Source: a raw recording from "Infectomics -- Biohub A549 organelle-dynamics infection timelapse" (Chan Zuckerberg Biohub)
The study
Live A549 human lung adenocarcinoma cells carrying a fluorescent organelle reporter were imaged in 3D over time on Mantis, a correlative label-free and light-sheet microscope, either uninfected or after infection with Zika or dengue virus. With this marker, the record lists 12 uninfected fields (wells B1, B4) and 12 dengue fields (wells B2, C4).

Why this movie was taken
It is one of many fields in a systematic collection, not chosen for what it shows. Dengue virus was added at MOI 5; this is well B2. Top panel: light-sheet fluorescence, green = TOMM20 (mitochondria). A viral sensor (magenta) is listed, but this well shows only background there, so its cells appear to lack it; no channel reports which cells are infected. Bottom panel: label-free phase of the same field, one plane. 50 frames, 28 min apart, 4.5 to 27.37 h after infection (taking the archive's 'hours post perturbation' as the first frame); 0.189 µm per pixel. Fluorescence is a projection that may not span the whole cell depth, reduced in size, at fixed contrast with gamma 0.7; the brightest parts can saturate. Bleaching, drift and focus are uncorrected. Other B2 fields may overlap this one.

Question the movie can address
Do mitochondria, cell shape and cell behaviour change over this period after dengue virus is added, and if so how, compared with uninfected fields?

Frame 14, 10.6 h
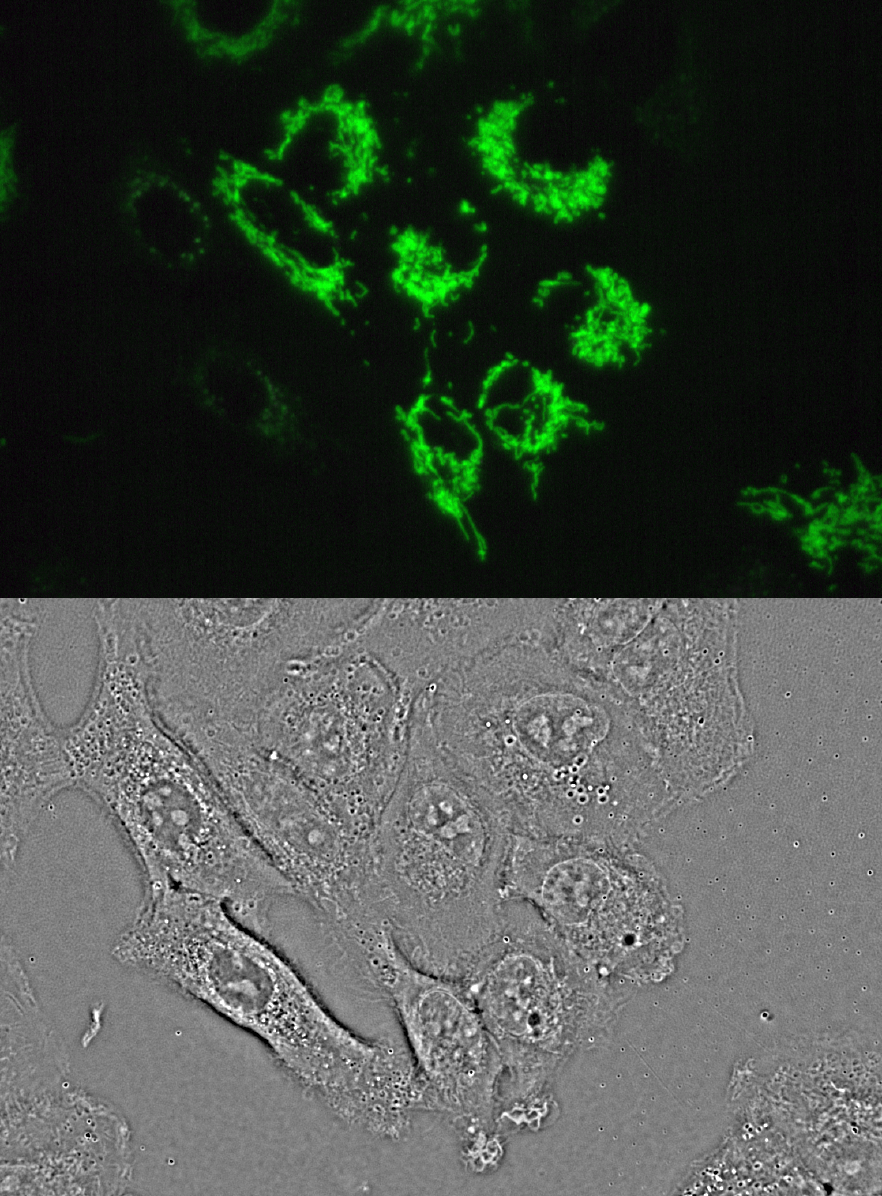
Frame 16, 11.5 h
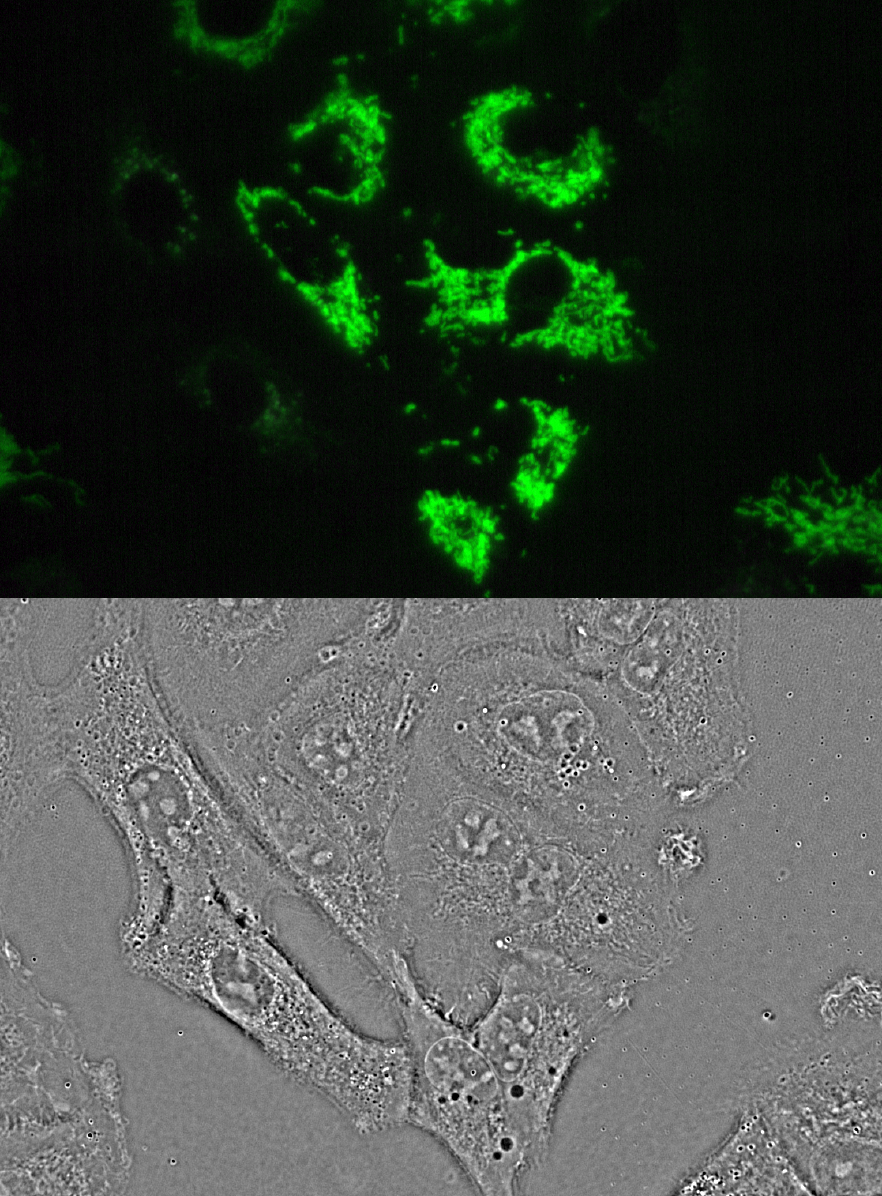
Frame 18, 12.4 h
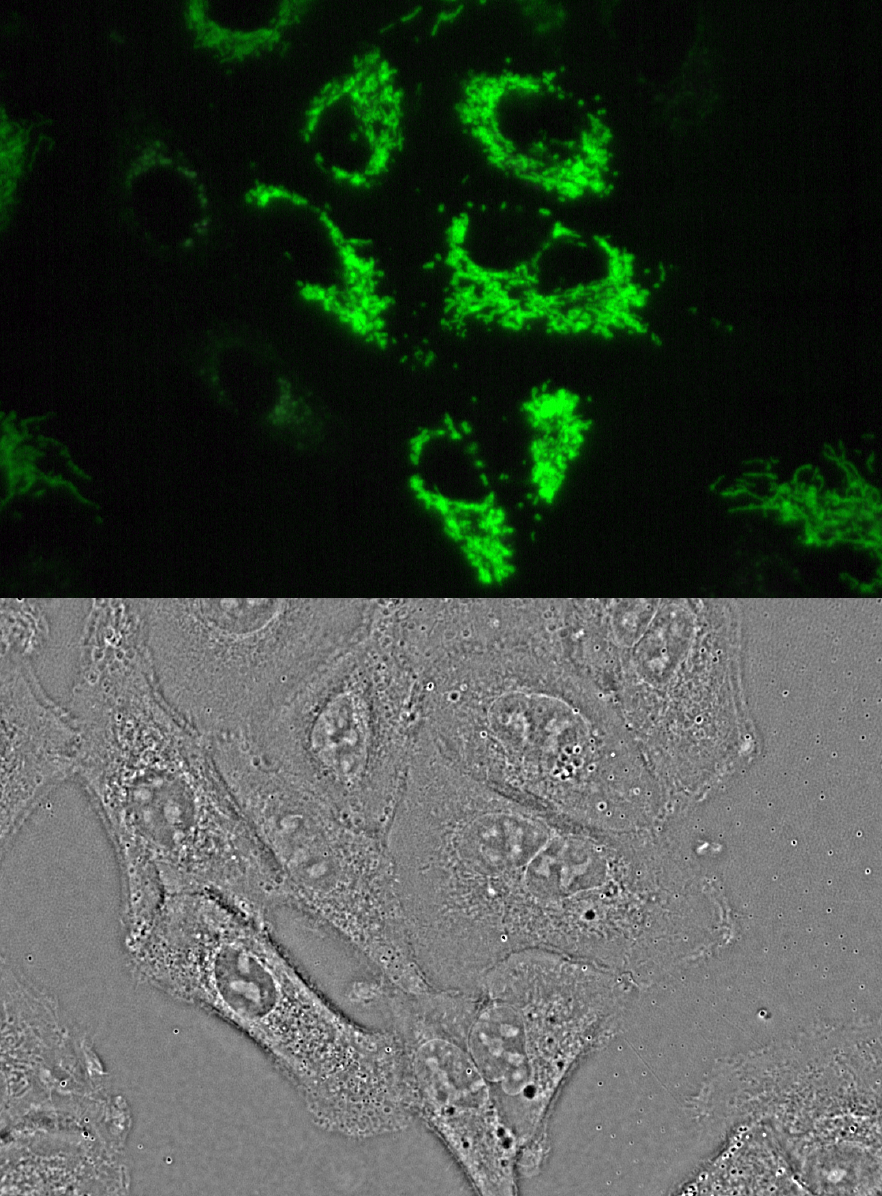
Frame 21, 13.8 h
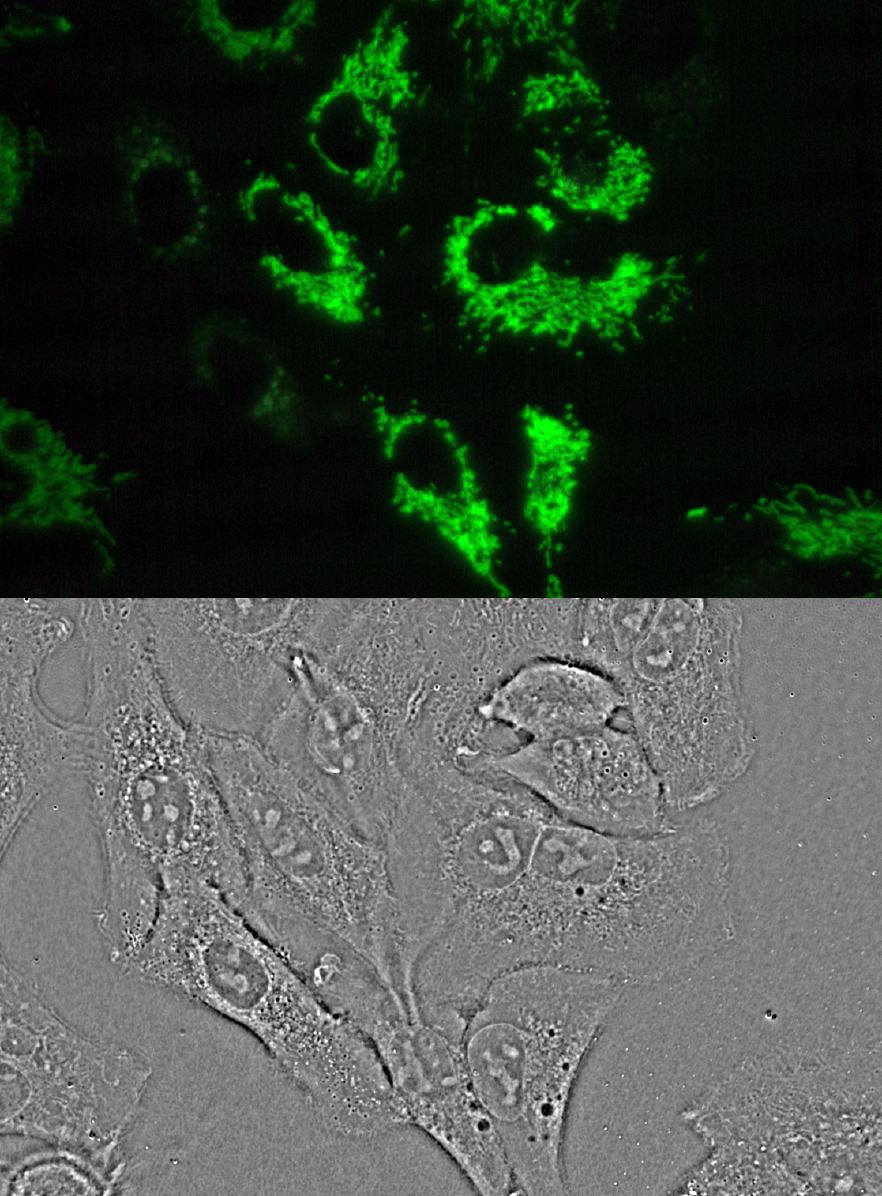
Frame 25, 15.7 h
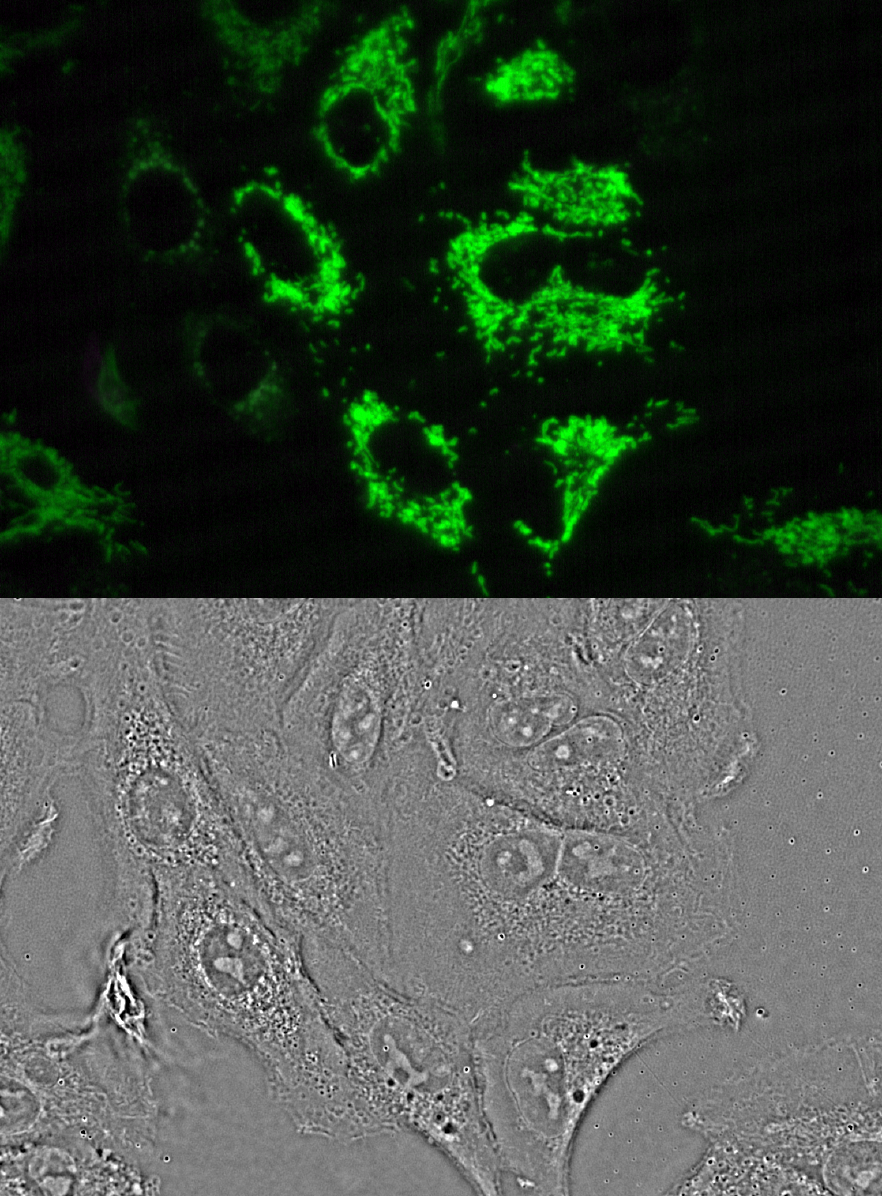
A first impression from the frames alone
Two fully spread sister cells come back together and behave as one binucleate cell. Seen: after the 9.2 h division both sisters flatten with separate nuclei (about 28 µm apart at 10.6 h) and a visible edge between them. The nuclei close to about 12 µm by 12.0 h. From 12.4 h one mitochondrial band runs under both and one lamella surrounds both, and at 22.7-23.2 h the margin contracts as a unit. Known: late bridge regression and cell fusion both produce binucleate cells, including without virus. Inference: cytokinesis failed hours after apparent separation. The delay and the intervening spread state are the unusual part.

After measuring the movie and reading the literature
Two separated sister cells merge back into one
In one of four divisions followed in this movie, two daughter lung cancer cells that had spread apart lost the boundary between them about two hours after dividing and then looked like one cell with two nuclei for about 15 hours; a similar but faster event in an uninfected well gives no reason to blame the virus.

What cannot be tested comes first: no raw z-planes, no membrane or midbody label and no photoactivation are available, so how the two cells joined is inferred.

What is seen is one case, 1 of 4 divisions followed in this movie. The central cell is round at 8.7 h and two daughters at 9.2 h; both then flatten. At 10.6 h their nuclei are about 28 µm apart, each has its own mitochondrial mass, and a thin line separates them. At 11.0 h the line is no longer seen. Within an hour the nuclei move from 25 to under 12 µm apart, and mitochondrial continuity goes from about 0.005 to 0.11, then to about 0.4 by 12.0-12.4 h. Two other sister pairs, one with nuclei about as close, stay at 0.001-0.023. From then on one margin surrounds both nuclei, and at 22.7-23.6 h it contracts as a unit.

Several measurements weaken this. The fluorescence is a projection, and overlap alone can mimic continuity: an unrelated neighbour reaches 0.35 at frame 31, so only the onset at frames 15-18, when that neighbour is at 0.017, counts. The first automatic version of the measure was erratic, and the seeds were placed by hand afterwards. A line between the nuclei lasts to the end, best read as two touching nuclear envelopes because it stops at their edges. The phase panel is one plane, so a membrane elsewhere could be missed. One binucleate cell is still the best reading, about 90%.

Late regression of cytokinesis is the likeliest cause, about 68%; fusion after completed abscission is next, about 22%. A midbody-like body sits on the interface at frames 12-14, but a pair that later separated shows one too, so it does not decide the matter.

Nothing ties this to dengue. No channel reports infection, and 1 of 5 other movies, an uninfected field, has a similar, faster event: two cleaved daughters at frame 10 look like one binucleate cell from frame 12 to 49. About five of nine other candidate divisions clearly stayed apart; the rest were unresolved. No rate can be given.

The record does not mention this. The course is in print: PMC4891019 (opened) reports about 20% of mitoses regressing after 4-16 h in chrysotile-treated cells, some after the bridge seemed resolved. The delay and the separated stage are therefore known. What is left is a single case in A549 without added fibres, with mitochondria followed through the merger: a new case of a known kind. A membrane and midbody label at 5 min intervals would separate regression from fusion.

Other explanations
1) Fusion of sisters after completed abscission, about 22%: fits the full spreading, the separate masses and the body lying apart at frame 15; against: they are sisters meeting at their division plane within about 2 h. Untested. 2) Two separate cells closely apposed or overlapping, about 10%: for: projection overlap alone gives continuity up to 0.35 with an unrelated neighbour, and the line between the nuclei lasts to frame 50; against: continuity begins exactly when the interface vanishes, while the neighbour is still at 0.017 at frame 18, the line stops at the nuclear edges, and the margin contracts as one. The lower sisters, with nuclei equally close, stay unjoined. 3) Dengue as the cause, cutting across the above, about 5-10%: no infection readout; a similar case is in an uninfected well. 4) Tracking error, under 2%: all frames 9-20 were viewed.

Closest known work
Nearest: PMC4891019 (opened, passages read; figures not seen): chrysotile-treated RPE-1 and LC-HK2 cells; around 20% of mitoses regress to one cell with more than one nucleus after 4-16 h in cytokinesis; Fig. 3A legend says that after 7 h the cells approached and fused into one binucleate cell; in some cases the bridge seemed resolved, but daughters approached or emitted protrusions and then fused (Fig. S3). Same: divided daughters come together hours later as one binucleate cell. Differs: fibres added, other lines, longer delay; mitochondria are not mentioned in the passages I read. PMC5438690 (opened, passages): unsuccessful mitosis in tumour spheroids giving binucleate cells; daughters do not first spread on glass. PMC4910772 (opened, passages): nanotubes in the contractile ring impair cytokinesis. Search openings only: PMC12217976, PMC8699595, PMC4936369, PMC5180086. Left as new: only a case without fibres in A549, with mitochondria followed. No dengue report was found in these searches.

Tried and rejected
First bottleneck measure (automatic seeds in a tight disc): erratic, 0.03-1.03, seeds probably fell in neighbouring cells; replaced by hand-placed seeds, a choice made after seeing the first result, so the second measure is not blind. Late continuity dropped as evidence because the unrelated neighbour reached 0.35. The midbody-like body dropped as evidence for failed abscission because a pair that separated also shows one. Automatic detection of mitoses missed events and caught dead cells, so no division rate. Pair in field_B_1_000001 rejected as a second case: its mitochondria stay in two masses, though it is dim.

